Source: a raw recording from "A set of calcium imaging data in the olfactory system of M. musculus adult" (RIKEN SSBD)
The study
In vivo two-photon GCaMP imaging compares activity during nasal airflow and during odors, in sensory neuron cell bodies, their axon terminals in olfactory bulb glomeruli, and mitral/tufted cells.

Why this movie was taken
It is one trial of a series on mechanosensory (airflow) responses; it was not chosen for what it shows and may be uneventful. It films olfactory sensory neuron cell bodies in the olfactory epithelium of a living mouse; the GCaMP variant is not recorded. The site and an unnamed odor are inferred from a folder name. Artificial sniffing is inferred at one cycle per 0.6 s. Stimulus times are not recorded; odor onset is estimated at about 49 s for the series and is uncertain. Both panels show the same 509 x 24 µm strip, 0.66 µm per displayed pixel. Top: gray fluorescence, lightly smoothed. Bottom: dF/F against the 42-47 s mean, 3 µm blur: black no change; red +18%, yellow +48%, white +90% or more; blue -15%, cyan -30%. The 282 frames, each the mean of 3 scans, are 0.106 s apart, from 30.0 to 59.8 s of a 60 s recording. There is no motion or bleaching correction, and airflow may move the tissue.

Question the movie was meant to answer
Does fluorescence in these cell bodies change during artificial sniffing or around the presumed odor period, and if so where, when and in which direction?

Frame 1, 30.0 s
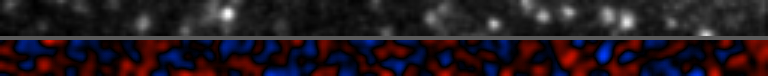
Olfactory sensory neurons sit packed in the nasal epithelium, each sending a dendrite with odor-sensing cilia to the airway and an axon to a glomerulus in the olfactory bulb. From other work, each mature neuron expresses essentially one odorant receptor. Binding raises cAMP through Golf and adenylyl cyclase III, opening CNG channels that admit calcium; chloride efflux through TMEM16B adds depolarization, and spikes open voltage-gated calcium channels in the soma, where GCaMP reports the rise. Some of these neurons also respond to airflow pressure, through the same cAMP cascade [PMC7198493], so this trial asks whether cell bodies follow artificial sniffs and whether a presumed odor adds to or suppresses that activity. Because somatic calcium and GCaMP decay slowly, 0.6 s sniffs may merge into a sustained rise rather than separate peaks.

At 30.0 s, about a dozen somata stand out from dimmer neighbours, unevenly scattered along the strip. Their brightness may reflect more GCaMP or higher resting calcium; one frame cannot separate these. Relative to the later 42–47 s reference, small increases and decreases intermingle and mostly do not match the bright somata, as expected from photon noise. The exception is one of two neighbouring bright somata, which is about 10% low. No cell is clearly activated or suppressed, and the tissue looks near its reference level, though weak sniff-driven signals could be hidden.

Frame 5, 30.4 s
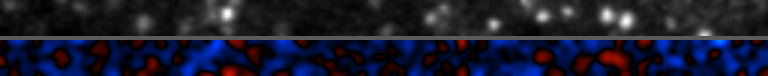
The epithelium dims slightly and broadly late in this interval: increases and decreases are roughly balanced until about 30.2 s, then most of the strip falls a little below reference by 30.3 s and further by 30.4 s, between the bright somata as well as near them. Suppression of many independently tuned neurons is an unlikely cause, since GCaMP usually decays more slowly than this. A small focus shift as airflow moves the tissue is more probable, and less than one sniff cycle cannot show whether it repeats.

Against that dimming, two neighbouring bright somata and the area around them rise modestly above reference. One of them was 5–10% below reference through 30.2 s. Calcium entry could brighten it, but the simultaneous background drop makes movement into focus at least as likely. No neuron shows a clear calcium response yet.

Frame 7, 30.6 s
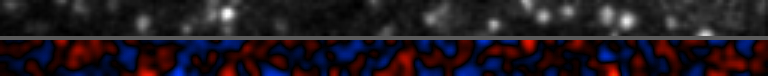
The epithelium recovers from its brief dimming: gains and losses are mixed again at 30.5 s, and by 30.6 s slight increases are somewhat more common. A dip and return within about 0.3 s, shared by somata and the tissue between them, fits the epithelium moving through the focal plane better than calcium falling and rising together in many independently tuned neurons. The timing would suit one 0.6 s artificial sniff, but a single dip cannot establish a rhythm.

The two neighbouring bright somata also lose their earlier pattern. One falls from above to below reference between 30.4 and 30.6 s and looks dimmer and less compact, while the increase shifts toward its partner, leaving by 30.6 s only a small patch at the partner's edge. So rapid a reversal weakens the calcium-entry explanation, since somatic GCaMP signals usually fade more slowly; small movement, plus photon noise, is more likely. No neuron shows a sustained response.

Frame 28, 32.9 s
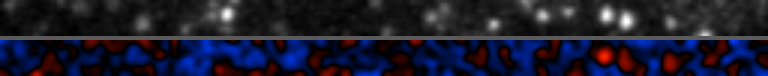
The epithelium is being moved by the artificial sniffs. The tissue dims by 1–2% and recovers about every 0.6 s, with dips near 30.4, 31.1, 31.6, 32.2 and 32.9 s, instead of building a sustained calcium signal. Somata and the tissue between them share the cycle.

The neighbouring bright pair shows why movement is the likelier cause. The less stable soma does the opposite of the tissue, sharpening and brightening in each dip and blurring between them, so its roughly 20% gain at 32.9 s probably reflects its return to focus more than calcium entry. Airflow pressing on the mucosa is a plausible driver.

One neuron departs from this cycle. A dimmer soma near the pair, 5–10% below reference at 32.1–32.3 s, jumps to about 20% above it by 32.5–32.7 s and is still about 10% up at 32.9 s, while the surrounding tissue dims. A fast rise centred on a single cell that outlasts the opposite sniff phase is probably a small calcium transient. With no neighbour joining in, spontaneous firing, which these neurons show in other preparations [PMC7198493], is a reasonable guess.

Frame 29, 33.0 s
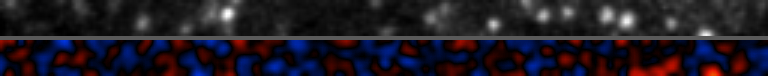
The epithelium returns from its sniff-linked dimming to a near-reference mixture of small gains and losses within about 0.1 s. Somata and the tissue between them recover together, which again fits the mucosa moving through focus, probably with airflow, better than many neurons changing calcium at once.

The bright pair supports this. The soma that was compact and about 20% up at 32.9 s is now dimmer and more spread out, and its gain has gone, too fast for ordinary GCaMP decay. Its partner stays bright. The dimmer soma nearby behaves differently: it is still about 10% up as the sniff phase reverses, so its gain is not simply focus, and calcium from its recent transient remains the better explanation. Weaker gains along the margin between it and the pair look like noise in this one frame.

A soma cut by that same margin brightens by roughly 25%. Calcium entry is possible, but a cell at the border is especially sensitive to displacement, so one frame cannot count as a response.

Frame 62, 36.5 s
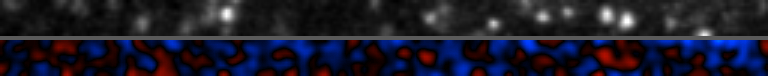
The dimmer soma near the bright pair is clearing a small calcium transient, while the other neurons show no lasting response. Averaged over sniffs, it is about 8% above reference around 33.4 s and about 4% up from 34 to 36 s, fading over roughly 2 s. A slow fall like this is what somatic calcium clearance and GCaMP unbinding should give, and sniff-linked movement, which reverses within 0.3 s, cannot. No other soma follows it, so a stimulus shared by many neurons is unlikely.

The rest of the epithelium stays at reference on average and keeps dipping about every 0.6 s. It is slightly raised at 33.6 s but lower at 34.7, 35.3 and 36.5 s because those moments fall near dim phases, not because the tissue is drifting.

The border soma has lost most of its 33.0 s gain by 33.6 s, so it shows no lasting response. Another soma is about 15–20% up at 33.6 s for a single frame, too brief for GCaMP. In the bright pair, the unstable soma is diffuse at 33.6 s, then compact and modestly brighter at 34.7 s, again consistent with refocusing.

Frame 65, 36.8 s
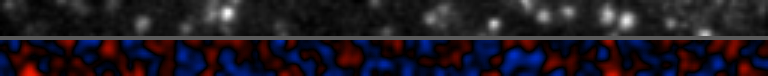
The epithelium comes out of another brief dim phase of the 0.6 s cycle with no neuron starting a sustained calcium response. Most of the strip recovers to a mixture of small gains and losses by 36.6 s. The tissue beyond the bright pair, the most depressed at 36.5 s, loses about half its deficit by then and is balanced by 36.7–36.8 s.

The bright pair repeats its earlier behaviour. At 36.5 s one soma is compact and the pair is modestly raised while the surrounding tissue is dim; by 36.6 s that soma is fainter and broader and the shared gain has broken up. The recurring opposition between sharp soma and dim tissue strengthens the case for mucosal movement through focus, probably with airflow, over calcium entry and clearance. Other small gains change place from moment to moment, as noise would.

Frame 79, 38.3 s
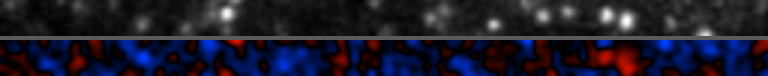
No olfactory sensory neuron develops a lasting calcium response; the epithelium continues to alternate between slightly dim and near-reference states with each sniff. Fluorescence is mixed or a little raised at 36.8, 37.3 and 38.1 s, but lower across much of the strip around 37.0, 37.5–37.7 and 38.2–38.3 s, which keeps the 0.6 s spacing seen since the recording began. Somata and the tissue between them share these swings.

The bright pair again moves against that background. The less stable soma is blurred or drawn out at 36.8 and 37.3 s, when the pair falls partly below reference, and compact at 37.0, 37.7 and 38.3 s, once in every dim phase. Opposite changes at one fixed rhythm fit airflow moving the mucosa through focus better than calcium, which would have to rise in one cell and fall in the others at each sniff.

At 38.3 s both somata reach roughly 20% above reference as neighbouring tissue dims. Calcium entry could add to this, but only a gain outlasting the next blurred phase would support it.

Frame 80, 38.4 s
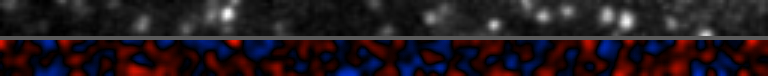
The epithelium rebounds from its dim phase within about 0.1 s, and no olfactory sensory neuron is left with a clear calcium response. At 38.3 s most of the strip lay below reference; by 38.4 s small gains slightly outnumber losses, in somata and in the tissue between them alike. A shared reversal this fast fits the mucosa moving back through focus, probably with airflow, better than many independently tuned neurons admitting calcium together.

The bright pair gives a first answer to the test set in the last note. The less stable soma blurs and drops from roughly 20% above reference to slightly below it, faster than GCaMP would normally decay, so its gain was mostly refocusing. Its partner stays compact and keeps a smaller gain, which could include some calcium but could equally reflect a different depth in the same moving tissue. It would need to stay raised over several cycles to count as activity.

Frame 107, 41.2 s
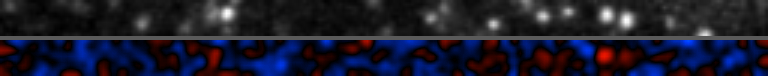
No olfactory sensory neuron holds a calcium response, and the epithelium keeps cycling with the 0.6 s sniff, dimming near 38.8, 39.4, 40.0, 40.6 and 41.2 s and recovering between.

The partner soma fails the persistence test I set: at 38.9 s it is broader and its gain has gone, so sustained activity there is unlikely. Its less stable neighbour is below reference at 40.3 and 40.8 s, then compact and roughly 20–25% up at 41.2 s as the tissue dims, repeating its earlier pattern.

The somata fall into two groups on this cycle. The pair and a soma on its mid-strip side brighten when the tissue dims; others, including the dimmer soma that had the earlier transient, fade with it. Cells lying on either side of the focal plane should do exactly this as the mucosa is pushed along the optical axis, whereas a shared airflow-driven calcium signal should raise the responding cells together. Another pair of neighbouring somata nearer mid-strip sharpens and blurs irregularly, with no sniff rhythm, so noise explains those changes better.

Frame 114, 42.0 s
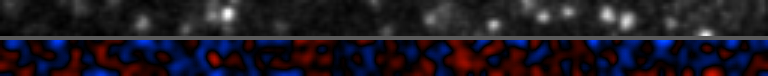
The epithelium goes through one full dim-recover-dim swing, and no olfactory sensory neuron is left with a calcium response. Fluorescence is low at 41.2 s, still slightly low at 41.3 s, slightly raised at 41.5 s, low again at 41.8–41.9 s and near reference by 42.0 s. The spacing of roughly 0.6 s continues the rhythm kept without a break since 30 s, which matches the presumed sniff, although no airflow record confirms the link.

The bright pair follows the swing. The less stable soma is compact and raised at 41.2 s, drawn out near or below reference at 41.3–41.7 s, compact and raised again at 41.8–41.9 s, then blurred with its gain largely gone at 42.0 s. Its partner gains briefly at 41.8 s. Loss within about 0.1 s again favours refocusing over calcium clearance.

The tissue dims in the same phase along the whole strip, with no delay from one end to the other, so the mucosa probably moves as a unit; how much each soma changes depends on its depth relative to the focal plane.

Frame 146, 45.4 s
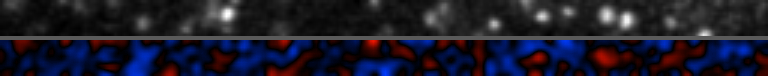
No olfactory sensory neuron develops a clear calcium response; the epithelium stays close to reference on average and keeps its 0.6 s dips, with slightly more losses than gains at 43.7 and 45.4 s because both fall in dim phases. This period lies within the 42–47 s reference itself, so activity sustained throughout it would be partly hidden.

One soma of the bright pair looks modestly raised at 42.5, 43.1, 43.7 and 44.2 s, near reference at 44.8 s and raised again at 45.4 s. Those raised moments all fall at or just after the dim phase of successive sniffs, when this soma is in focus. Between them it falls back, and averaged over whole cycles it stays within about 2% of reference. This is the same refocusing as before, and there is no sign of calcium entry.

The distant soma and its neighbour, merged at 42.0 s, look more separate by 42.5 s. Their separation fluctuates from frame to frame without following the sniff or bringing a lasting gain, so it does not indicate activation. Elsewhere, small gains and losses change place between samples, as noise would.

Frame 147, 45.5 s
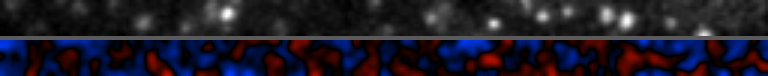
No olfactory sensory neuron begins a calcium response here. The epithelium stays close to reference, and the slight excess of losses at 45.4 s becomes a more even mixture of small gains and losses by 45.5 s.

In the bright pair, the soma raised at 45.4 s dims, and its gain gives way to a weaker one around its partner. Losing the gain within about 0.1 s is too fast for ordinary GCaMP clearance, and it comes as this sniff's dim phase ends, which again points to tissue movement, probably driven by airflow.

Another soma, between the pair and the middle of the strip, becomes brighter, reaching roughly 20% above reference, while dim tissue right beside it falls by about 15%. Calcium entry could brighten the cell but would not explain the neighbouring loss; a small displacement could produce both, and photon noise may contribute. One sample cannot establish activation.

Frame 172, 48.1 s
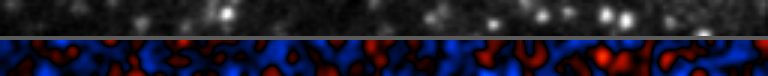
No olfactory sensory neuron shows a clear calcium response. The epithelium keeps its 0.6 s cycle: it is near or above reference at 45.9 and 46.3 s and dims near 46.6, 47.2, 47.7 and 48.3 s, recovering between dips in somata and diffuse tissue alike.

The less stable soma of the pair is elongated and near reference at 46.3 s, but compact and roughly 20–30% raised at its centre at 47.3, 47.7 and 48.1 s; its partner joins more weakly at 47.7 and 48.1 s. This is not a held gain, because the unstable soma drops about 10% below reference at 47.5 s and again slightly below it at 48.0 s. Loss and return within 0.2–0.3 s, in step with the tissue, fits refocusing rather than calcium. Averaged over whole sniffs the pair is only about 4–7% up by 48 s, which a small shift in resting focus could produce; weak calcium entry cannot be excluded. This precedes the estimated odor onset, itself uncertain.

The soma between the pair and mid-strip loses its 45.5 s gain by 46.3 s, so activation there is unsupported.

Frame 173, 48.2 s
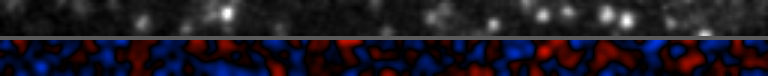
No olfactory sensory neuron begins a clear calcium response; the epithelium rebounds from a dim moment, as it has repeatedly. Losses dominate much of the strip at 48.1 s, but by 48.2 s small gains and losses are mixed in somata and in the tissue between them. The diffuse tissue beyond the bright pair loses most of its deficit. This fast, shared recovery again favours the mucosa moving through focus, probably with airflow.

The less stable soma of the pair becomes dimmer and less sharp, and its 20–30% gain shrinks to a weaker, spread-out one. Losing that much within about 0.1 s is too fast for ordinary GCaMP clearance, so refocusing probably made up most of it. A small calcium component could remain in what is left.

A soma on the mid-strip side of the pair now rises roughly 20%, which is within the earlier flicker and needs to persist to count.

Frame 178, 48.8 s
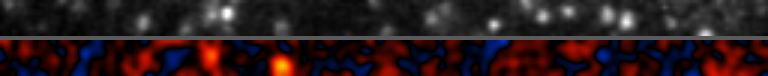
Two dim olfactory sensory neurons now show the best candidates for calcium entry since the small lone transient near 32.5 s. Both are near reference at 48.3 s and only weakly raised just before 48.5 s. By 48.6 s the more isolated soma has risen about 30%, and it reaches roughly 40–45% by 48.8 s. The other, beside the strip's brightest soma, rises to about 20–30%, while that bright neighbour changes little. A fast rise that stays centred on the same cells is what GCaMP should report when channels open and spikes follow.

The start precedes the estimated odor onset by about 0.4 s, within its uncertainty, so selective odor activation is plausible but an airflow response remains possible.

The rest of the epithelium dims at 48.3–48.5 s and then rises slightly above reference, and the less stable soma of the pair sharpens and fades as before. Movement may therefore contribute to the candidates' gains, and persistence through the next dim phase is the test. The soma on the mid-strip side of the pair that rose at 48.2 s keeps flickering between about 0 and 10% without a lasting gain.

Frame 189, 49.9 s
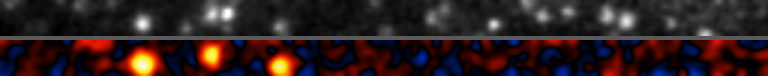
Three olfactory sensory neurons are now in a sustained calcium response, the first strong one in this trial. The two candidates pass the persistence test: they stay raised at 49.0 and 49.5–49.7 s while much other tissue dims. The isolated soma climbs to 60–70%, sagging to about 50% in one dim sniff phase, and the one beside the strip's brightest soma climbs more slowly to roughly 60%. A third soma, on the other side of that bright cell, starts about 0.2–0.3 s later, rising from about 15% at 48.8 s to 50% at 49.2 s and 80–85% at 49.9 s. A fourth, dim soma cut by the strip's margin near the third begins a weaker rise from about 49.2 s and is 15–20% up by 49.9 s.

Calcium entry now explains these gains far better than focus. The bright pair's less stable soma still gains and loses its signal within about 0.2 s, whereas the responders keep theirs.

Most neighbours stay near reference, as expected if only some receptors bind an odor. The same three neurons also rise at about 48.5 s in three other trials of the series, so a timed stimulus drives them. Because presumed sniffing evoked nothing similar earlier, odor is the likelier trigger; different receptor affinities could explain the staggered onsets. Without stimulus times, changed airflow remains possible.

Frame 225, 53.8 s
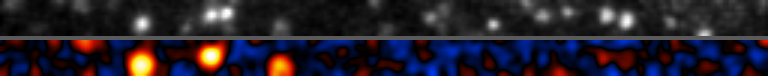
The three strongly responding olfactory sensory neurons reach their peak and begin to decline at different rates, while most neighbours, including the bright soma touching one responder, stay nearly unchanged. The third soma reaches 90% or more, the top of the scale, around 51–52 s and eases to about 80% by 53.8 s. The one beside the bright soma reaches 90% slightly later, near 52 s, and has barely declined. The isolated soma peaks at about 80% near 51.4 s and falls fastest, to about 60% averaged over sniffs by 53.8 s; its 40–45% at that instant is a dim sniff phase. A 0.6 s ripple rides on all three, in the same phase as before the response, and it is largest in the isolated soma. Focus changes acting on brighter cells would produce this, though a small calcium ripple cannot be excluded.

The soma at the margin near the third holds about 15–25% throughout, so it is a weaker fourth responder, partly outside the strip.

Prolonged calcium entry, integrated by slow GCaMP, probably sustains these signals. Feedback inhibition of CNG channels by calcium–calmodulin [PMC7198493] could explain the isolated soma's faster decline; stimulus offset could contribute, but its time is unknown. Other tissue is about 1% raised near 51 s and back at reference by 53.8 s, so there is no suppression and no sign of bleaching.

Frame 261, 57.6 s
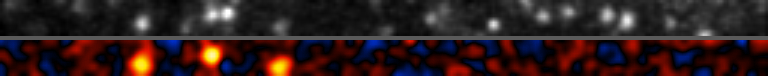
All three strongly responding olfactory sensory neurons remain well above reference as the response declines. Averaged over sniffs, the third soma falls from about 80% at 53.8 s to about 55% by 56.5 s and then more slowly. The one beside the bright soma eases from about 87% to just under 70%, and the isolated soma from about 58% to 45%.

A decline spread over many seconds suggests calcium entry continues at a reduced rate, since GCaMP alone would usually fade further. Partial adaptation of the cAMP–CNG pathway to a lingering odor could produce this; slow odor clearance after an unseen offset could too.

The fourth responder, at the margin near the third soma, stays about 15% up on average; its disappearance at 55.7 s lasts only a moment, as sniff movement and noise in a dim cell would allow. Non-responding tissue stays within about 0.2% of reference once the sniff dips are averaged out, which argues against both bleaching and broad suppression.

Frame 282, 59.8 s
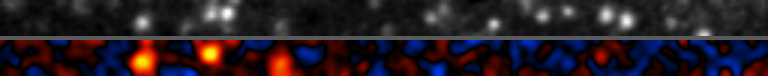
Four olfactory sensory neurons are still in their calcium response when the recording ends, so its full decay is not seen. The one beside the bright soma eases from just under 70% to about 60%. The third soma stays around 50% on average, but it sharpens and rises to about 75% at 58.3 s, blurs and falls to about 40% at 58.6 s, then recovers to about 60% by 59.1 s. That swing is probably focus riding on steady calcium. The isolated soma drops to about 25–30% at 58.6 and 59.1 s, regains about 45% when compact at 59.5 s, then falls again; its sniff average declines from about 45% to 35%, so further decline is real though partly confounded by movement. The weak responder at the margin fades to about 10%.

Sustained calcium entry through partly adapted cAMP signalling, or slow odor clearance, could maintain these signals.

Other tissue still follows the 0.6 s cycle around reference, and the unstable soma of the pair again brightens as its surroundings dim at 58.6 s. Overall, this trial shows one small lone transient near 32.5 s and a selective, lasting increase in four cells near the presumed odor onset. The sniff-locked changes are best explained by movement, and there is no convincing suppression.

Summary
Each olfactory sensory neuron generally expresses one odorant receptor. Receptor binding raises cAMP, opens CNG channels and drives spiking, and GCaMP reports the resulting calcium in the soma. Throughout the recording the epithelium dims and recovers every 0.60 s, in somata and the tissue between them, while some somata do the opposite. Mucosal movement through focus, probably with airflow, explains this best. Before 48.5 s, only one soma showed a calcium event: a jump to about 20% near 32.5 s that faded over roughly 2 s, probably spontaneous.

At about 48.5 s two dim neurons began a sustained rise, a third followed 0.2–0.3 s later, reaching 50% by 49.2 s, and a fourth at the margin rose weakly from about 49.2 s. The three strong responders peaked at roughly 80% to over 90% between 51 and 52 s, the weak one near 20–25%, and all declined slowly. At 59.8 s the strong three were still up by about 30–60%, while most neighbours stayed near reference. Odor binding is the likelier trigger. Partial adaptation of the cAMP pathway or slow odor clearance could explain the partial decline.

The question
The movie answers partly. Around the presumed odor period, yes: fluorescence increases in three somata strongly and a fourth weakly, starting at about 48.5 s and lasting to the end. Comparing 48.2 s (no response) with 48.8, 49.9, 51.8 and 59.8 s shows this clearly. The same cells rise at the same time in three other trials, so the trigger is a timed stimulus. No soma outside this group shows a lasting fall of more than about 5%, so no convincing suppression appears.

For artificial sniffing, fluorescence does change at every cycle: about 1% up and down in the tissue and about 8% in the opposite direction in one soma of the bright pair. The opposed directions, fixed phase and accompanying sharpening and blurring (36.5–36.8, 38.3–38.4 and 41.2–42.0 s) indicate movement. Calcium ripples of a few percent could hide beneath it. Sniffing responses already steady before 30 s would also be missed, because no airflow-free baseline is shown. Without stimulus times, odor cannot be proved as the cause, and a change in airflow at 48.5 s would look the same.

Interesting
The responders differ in time course: the isolated soma starts early and declines fastest after its peak, while the one beside the bright soma climbs slowest and holds longest. Different receptor affinities or adaptation rates could cause this. I am fairly confident of the differences, not of the cause; which cell rises highest is uncertain because two reach the top of the scale. Concentration series with timed odor pulses and motion correction would test it.

All four responders lie within about 130 µm of a 509 µm strip. This could reflect receptor zones, local odor access or chance; with four cells, confidence is low. Wider fields, several odors and receptor identification in the responding cells would help.

The brightest somata do not clearly respond, whereas initially dimmer cells do, including one touching a bright soma. High resting fluorescence could mean raised basal calcium, more GCaMP or unhealthy cells, which would leave less range to respond, or simply receptors that do not bind this odor. The contrast is clear here, its meaning uncertain. A calcium-independent reference fluorophore, an odor panel and forskolin to raise cAMP directly would separate these.

The soma with the lone early transient does not respond at 48.5 s here, but shows several transients after 50 s in another trial. Olfactory sensory neurons fire spontaneously in slices [PMC7198493], so this may be basal activity; longer recordings without stimuli would show it.

